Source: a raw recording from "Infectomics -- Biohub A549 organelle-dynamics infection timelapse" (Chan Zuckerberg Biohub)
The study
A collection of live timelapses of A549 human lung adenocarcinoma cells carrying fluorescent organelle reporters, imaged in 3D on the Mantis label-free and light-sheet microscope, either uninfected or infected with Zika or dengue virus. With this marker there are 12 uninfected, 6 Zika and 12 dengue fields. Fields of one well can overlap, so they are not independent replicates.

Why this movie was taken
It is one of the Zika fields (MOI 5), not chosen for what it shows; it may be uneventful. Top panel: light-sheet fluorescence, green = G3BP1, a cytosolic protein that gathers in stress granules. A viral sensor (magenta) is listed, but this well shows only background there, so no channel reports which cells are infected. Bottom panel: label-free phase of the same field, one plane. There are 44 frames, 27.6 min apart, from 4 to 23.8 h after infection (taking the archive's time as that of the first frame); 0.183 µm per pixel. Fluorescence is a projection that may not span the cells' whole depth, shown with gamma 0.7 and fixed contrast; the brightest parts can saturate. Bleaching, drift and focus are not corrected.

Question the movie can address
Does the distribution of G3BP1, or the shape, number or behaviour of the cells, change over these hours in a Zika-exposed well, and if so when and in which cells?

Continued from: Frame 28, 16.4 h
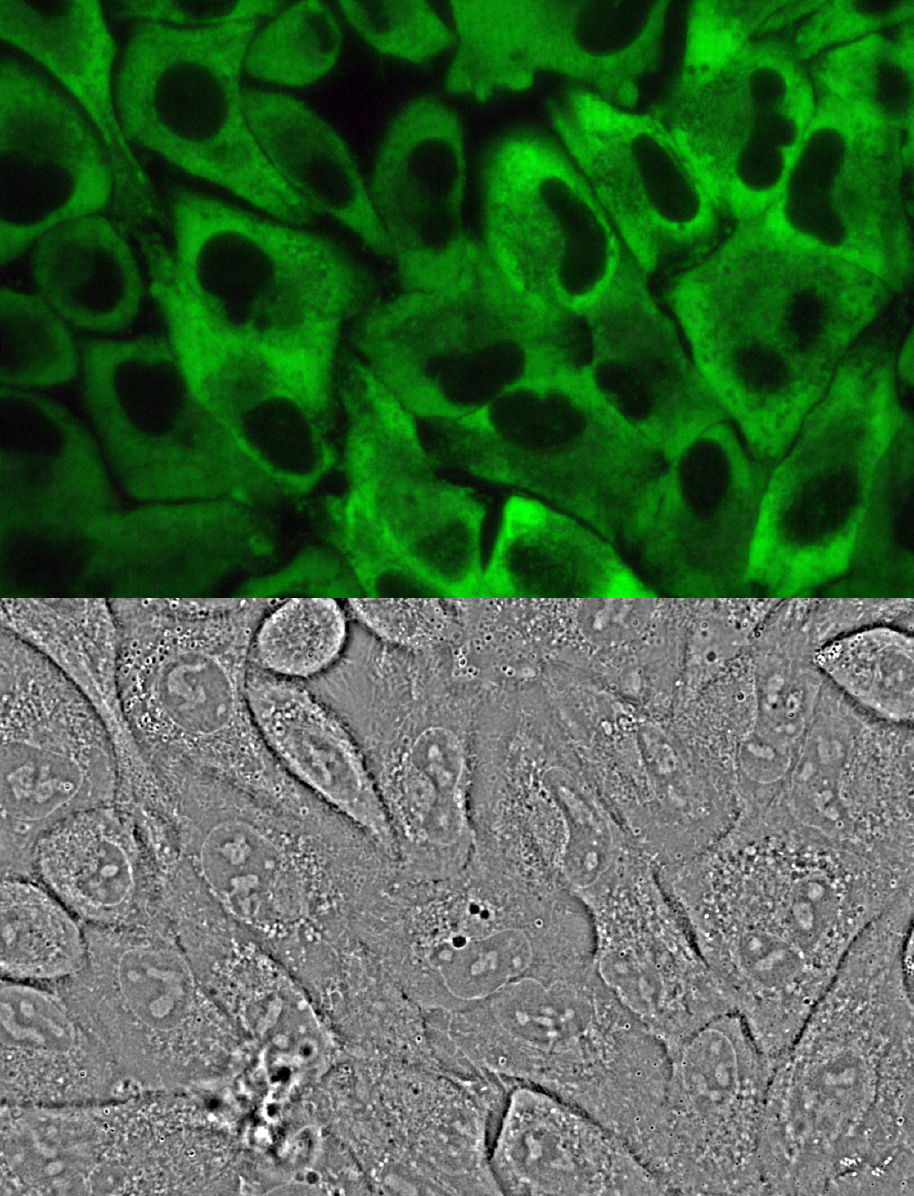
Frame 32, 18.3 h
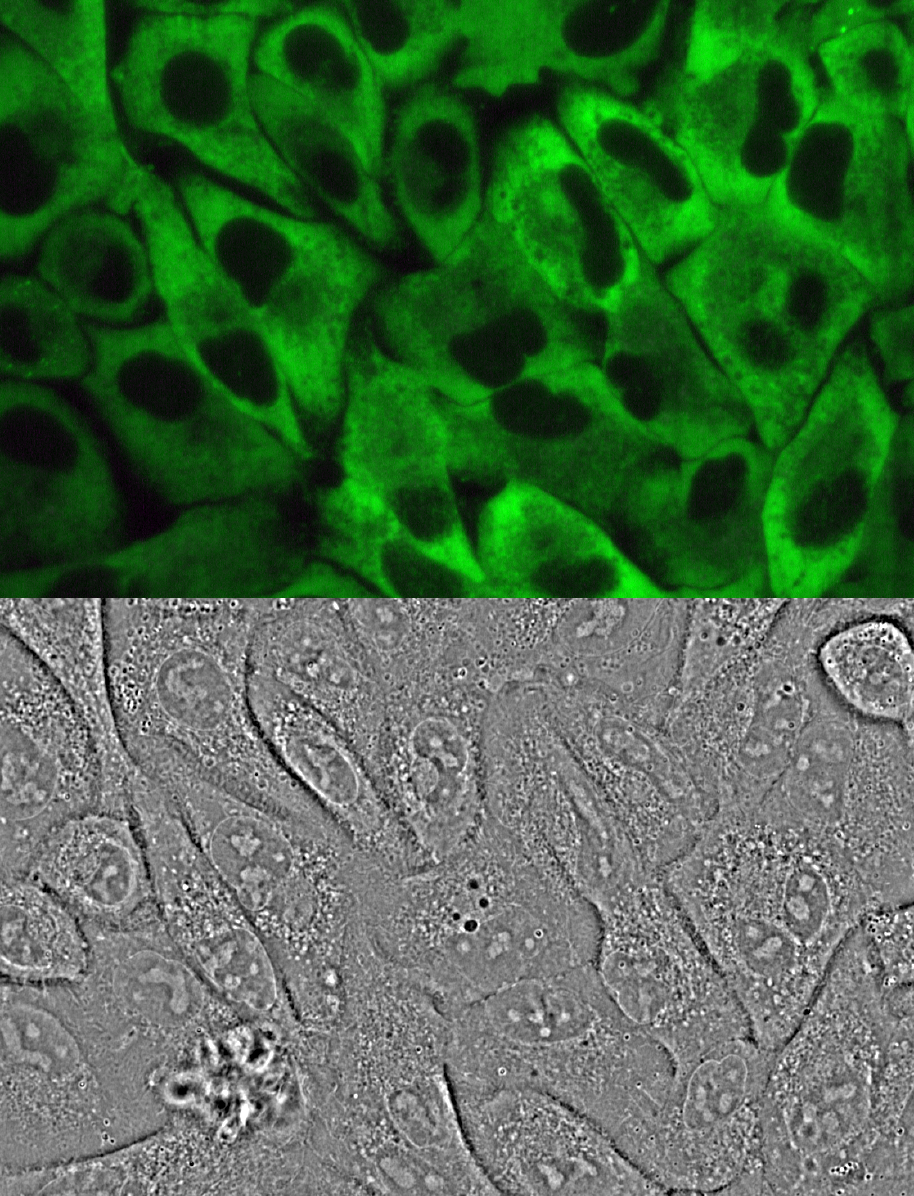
Two cells now hold several separate G3BP1 puncta each, the nearest this field has come to a stress-granule response. Tiny foci appear by 17.4 h in a compact, dim cell at the left margin and persist through 18.3 h. A cell at the upper-right corner shows a similar scatter by 17.8 h. Persistence over two or more frames suggests real condensates, perhaps granules formed as translation falls, whether from viral RNA sensing or another stress. The foci are small and most G3BP1 stays diffuse, so aggregates remain possible. Their neighbours stay smooth, and infection cannot be assigned.

Elsewhere, the round daughter at the upper margin flattens by 16.9 h, then spreads over the vacated substrate, leaving little open space. The cell beside the dead remains gathers G3BP1-rich cytoplasm behind its nucleus at 17.4 h, then tapers into a pointed tail. Small G3BP1-free spots become clearer around the nucleus of the bright left daughter, probably vesicles or droplets. No new mitosis or death is evident.

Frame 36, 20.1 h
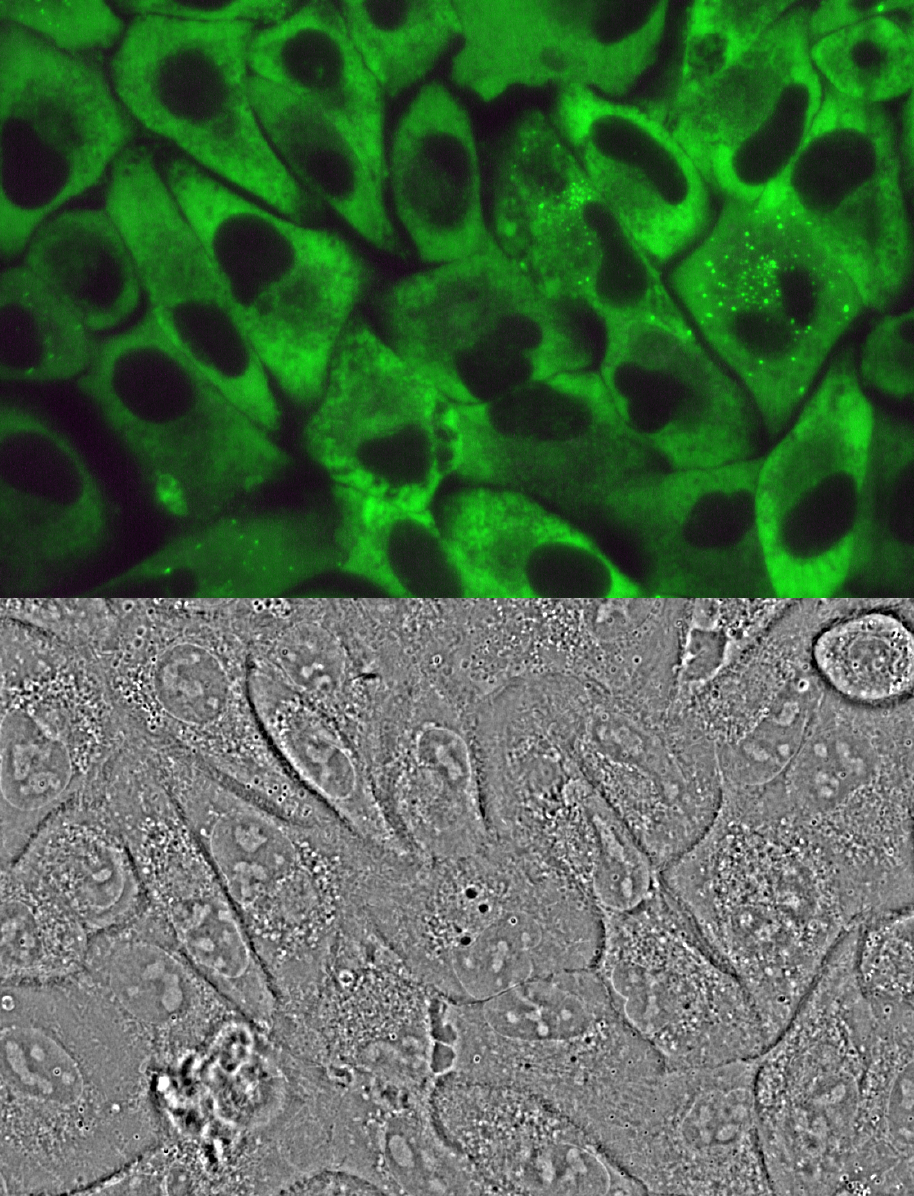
Two cells assemble the field's first convincing stress-granule-like arrays within the same half hour. The binucleate cell right of centre and a bright cell at the upper-left corner are both smooth at 18.3 h and hold many scattered G3BP1 foci at 18.7 h, about 35 in the binucleate cell. There they persist and reach about 50 by 20.1 h, many crowding around its nuclei; the corner cell still has foci at 19.2 h while pulling back out of view. Such rapid condensation fits eIF2α phosphorylation. In Zika-infected A549 cells PKR causes this after 12 h, though without general translation arrest (PMC10653888), so PKR sensing of viral RNA is a plausible trigger, but other stresses could do this.

The left oval-nucleus daughter follows a different course. Large, irregular G3BP1-poor areas open in its cytoplasm at 19.2–19.7 h, then partly refill as foci cluster beside its nucleus by 20.1 h and its diffuse signal dims. They could be vacuoles, as in the ER-derived ones known from Zika-infected cells (PMC6971992), or thinned cytoplasm, since phase shows smooth areas and clefts along its edge. A dim cell at the lower margin gains sparse puncta from 19.7 h, and a cell near the dead remains has G3BP1-free spaces along one edge at 20.1 h.

Most neighbours stay smooth, so the response is cell by cell, as uneven infection would predict without proving it.

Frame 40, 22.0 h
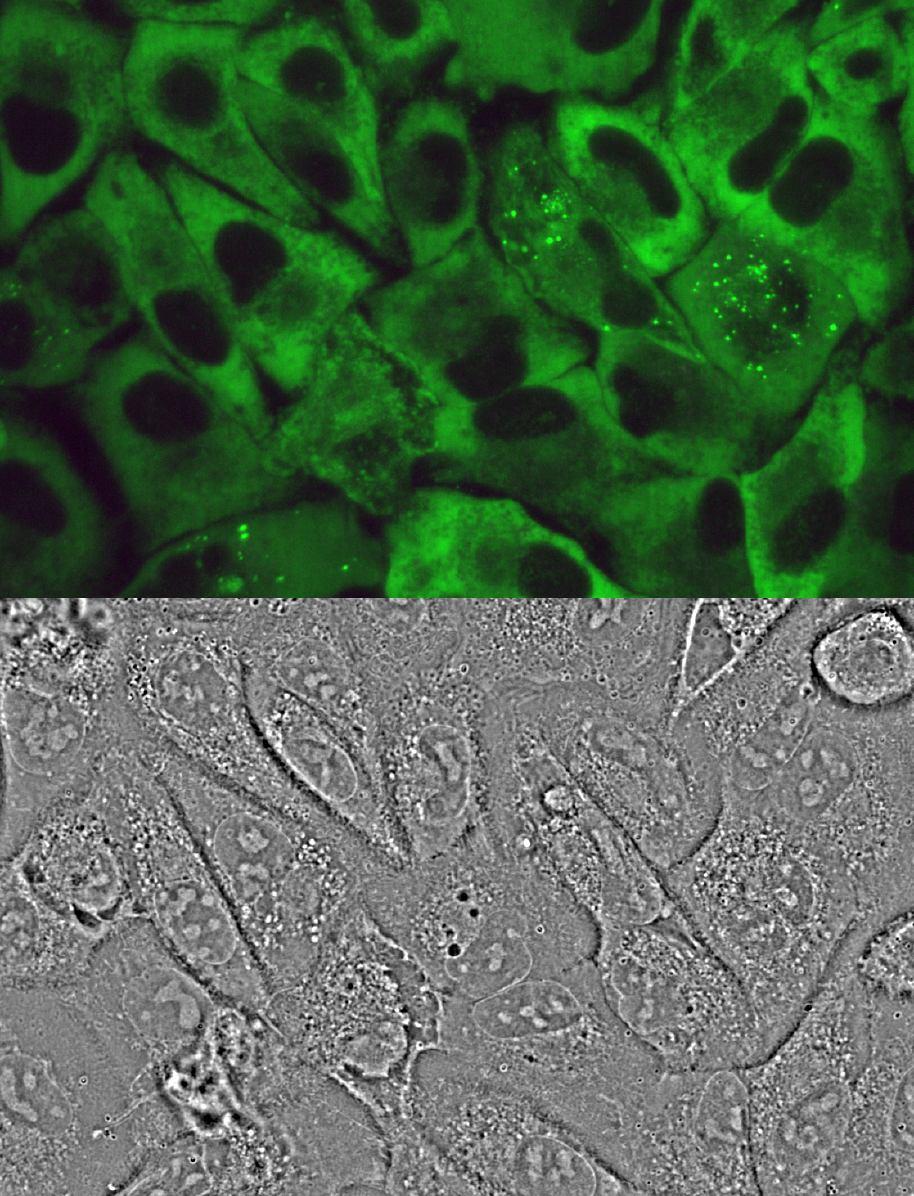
The granule response spreads and persists while a granule-poor neighbour begins to fail. In the left oval-nucleus daughter, foci brighten and some enlarge between 20.6 and 22.0 h, while their number holds near 25. In the lower-margin cell the puncta multiply from about 10 to 15–20, several brighten, and a cluster of tiny foci gathers beside its nucleus. Granule growth and fusion would fit the larger bodies, but aggregates remain possible. The binucleate cell keeps its array throughout, so its stress is sustained.

At the upper-left corner, where the cell that formed foci at 18.7 h has withdrawn, a refractile, blebbed mass enters view at 20.6 h and stays. It is probably a dying cell, and could be that one.

The cell near the dead remains pulls away along its scalloped edge, opening clefts to its neighbours. Its G3BP1 dims and turns patchy, and nuclear exclusion fades although a nucleus is still outlined in phase at 22.0 h. That suggests early death with a failing nuclear barrier, though overlying cytoplasm could blur the nucleus. It has not fragmented, and it shows only small irregular specks, so a full granule array need not precede decline. The bright cell below it disappears from its site between 21.5 and 22.0 h, probably retracting. At the left, a dim cell beside the puncta-bearing one also withdraws its edges by 21.5 h. Infection remains unassigned.

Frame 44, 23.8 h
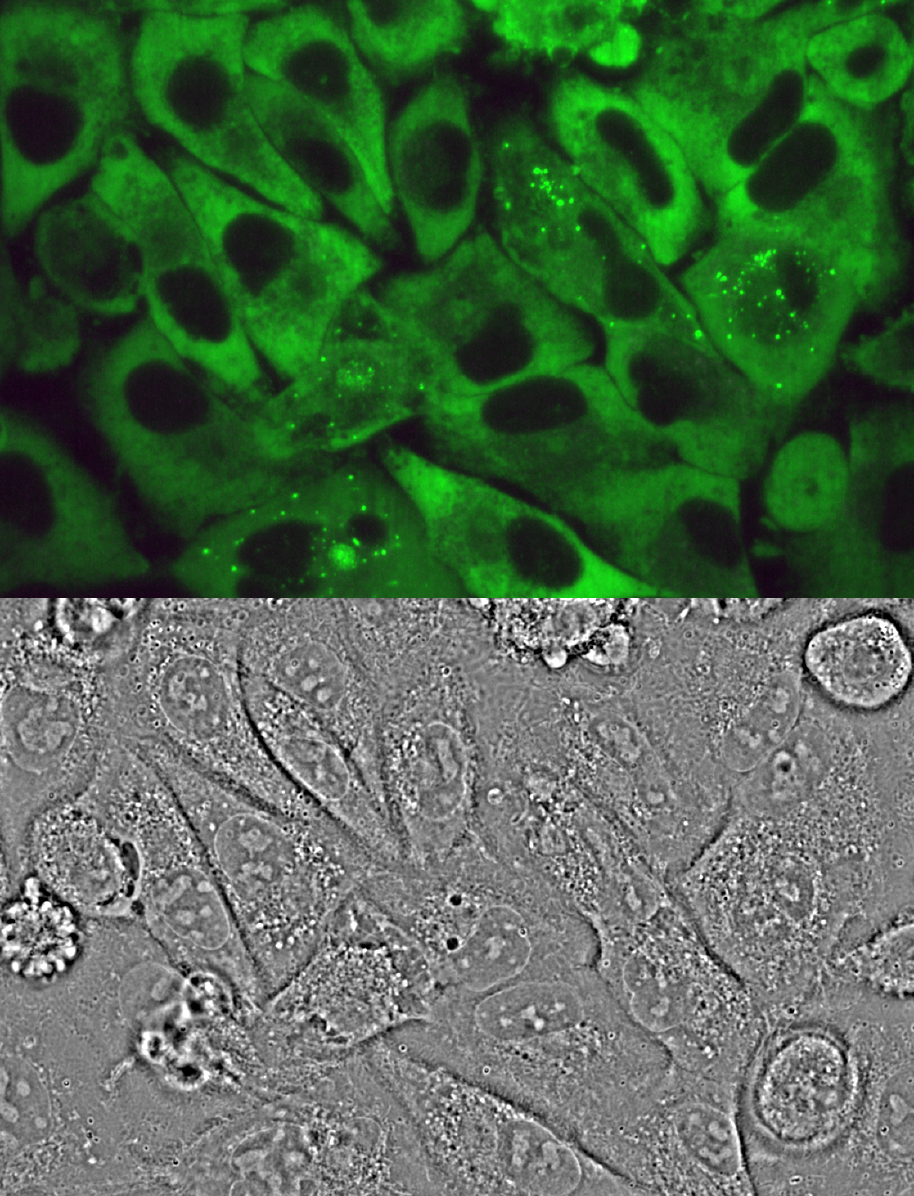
Between 22.0 and 23.8 h, death, mitosis and granule persistence occur side by side. The upper-margin cell, smooth and flat at 22.0 h, is a ball of radiating blebs by 22.4 h and stays blebbed, probably apoptotic, without having shown granules. At the left margin, the puncta-bearing cell keeps its foci at 22.9 h, blebs by 23.3 h and is a refractile cluster by 23.8 h. So cells die both with and without visible granules.

The bright cell at lower right loses nuclear exclusion by 23.3 h, then rounds with G3BP1 throughout and a faint central ring, probably prometaphase chromosomes. Cycling therefore continues.

The binucleate cell and the left oval-nucleus daughter keep their arrays; in the daughter, the typical focus widens from about 0.6 to 0.9 µm at a steady number, as growing granules would. The lower-margin cell gains more scattered foci and its perinuclear cluster becomes a large, bright body. The cell near the dead remains has smoothed its edge and closed clefts while acquiring many small foci, which weakens my early-death reading. The late onset fits infection, since eIF2α phosphorylation in Zika-infected A549 cells rises after 12 h and peaks at 24 h (PMC10653888), but infection remains unassigned.

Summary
G3BP1 stays dispersed while mRNAs are being translated. When eIF2α phosphorylation stalls translation, it condenses with released mRNA into stress granules. In this Zika-exposed well, from 4 to about 17 h, A549 cells mainly moved, divided and filled the open substrate. They lost nuclear exclusion of G3BP1 at envelope breakdown and regained it within about one or two frames of division. Early perinuclear specks were few and mostly transient. One cell, poorly attached and round since 4 h, blebbed and fragmented at 11.8–12.3 h; another equally round cell survived to the end.

Several small puncta appeared in one left-margin cell at 17.4 h and another at upper right by 17.8 h. At 18.7 h the binucleate cell and an upper-left cell both formed convincing granule-like arrays, followed by the lower-margin cell from 19.7 h, the left daughter of the oval-nucleus cell at 20.1 h and the cell near the dead remains by 22.4 h. Most neighbours stayed smooth. A refractile, probably dying cell entered the upper-left corner at 20.6 h, and two more cells blebbed, at 22.4 and 23.3 h, one without visible granules and one with puncta, while another entered mitosis.

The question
The movie answers this partly. G3BP1 distribution clearly changes late and cell by cell: frames at 4.0–16.4 h show mostly diffuse signal, whereas those from 18.7 h show sustained foci, with four clearly affected cells at 23.8 h. Counted alike in sampled frames, sharp foci in the field rise from 7–18 up to 18.3 h to 58 at 18.7 h and about 110 at 23.8 h; two fields of an uninfected well stay at 3–16 throughout. Cell number rises through repeated divisions, mitosis being seen from the first frames to 16.4 h (8.6 and 11.4 h are clear) and again at 23.3 h, with none visible between. Shape changes mostly reflect motility and mitosis, except for three clear deaths (12.3, 22.4 and 23.3 h) and the probable one at 20.6 h. The contrast with uninfected fields and the late onset fit infection: in Zika-infected A549 cells PKR phosphorylates eIF2α after 12 h, peaking at 24 h (PMC10653888). But infected cells are unmarked and only one well of each kind was compared, so no granule or death can be attributed to Zika in a given cell. Small foci could also be aggregates, and cells entering or leaving view limit counts.

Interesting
1. The oval-nucleus cell's daughters diverge: by 23.8 h the left holds about 20 foci while the right stays nearly smooth. This could reflect unequal infection or stress thresholds. The difference is clear; its cause is not. Track sister pairs, then stain for viral dsRNA, phospho-eIF2α and a second granule marker.

2. In that left daughter, G3BP1-poor areas opened at 19.2–19.7 h, just before foci clustered. This could mean ER vacuolation preceding the stress response, or a brief thinning and retraction of its cytoplasm. Confidence is low, from one cell. Combine an ER reporter with fluid-phase dextran, in infected and mock wells.

3. Dark vacuoles in the large spread cell were apparently inherited by one daughter at 11.4 h, and similar bodies remain beside its nucleus at 23.8 h. Such persistence weakens my macropinosome reading for these bodies and suggests lysosome-related storage. Confidence is moderate for persistence, low for identity. Pulse-chase dextran with LAMP1 and lipid-droplet labels would test it.

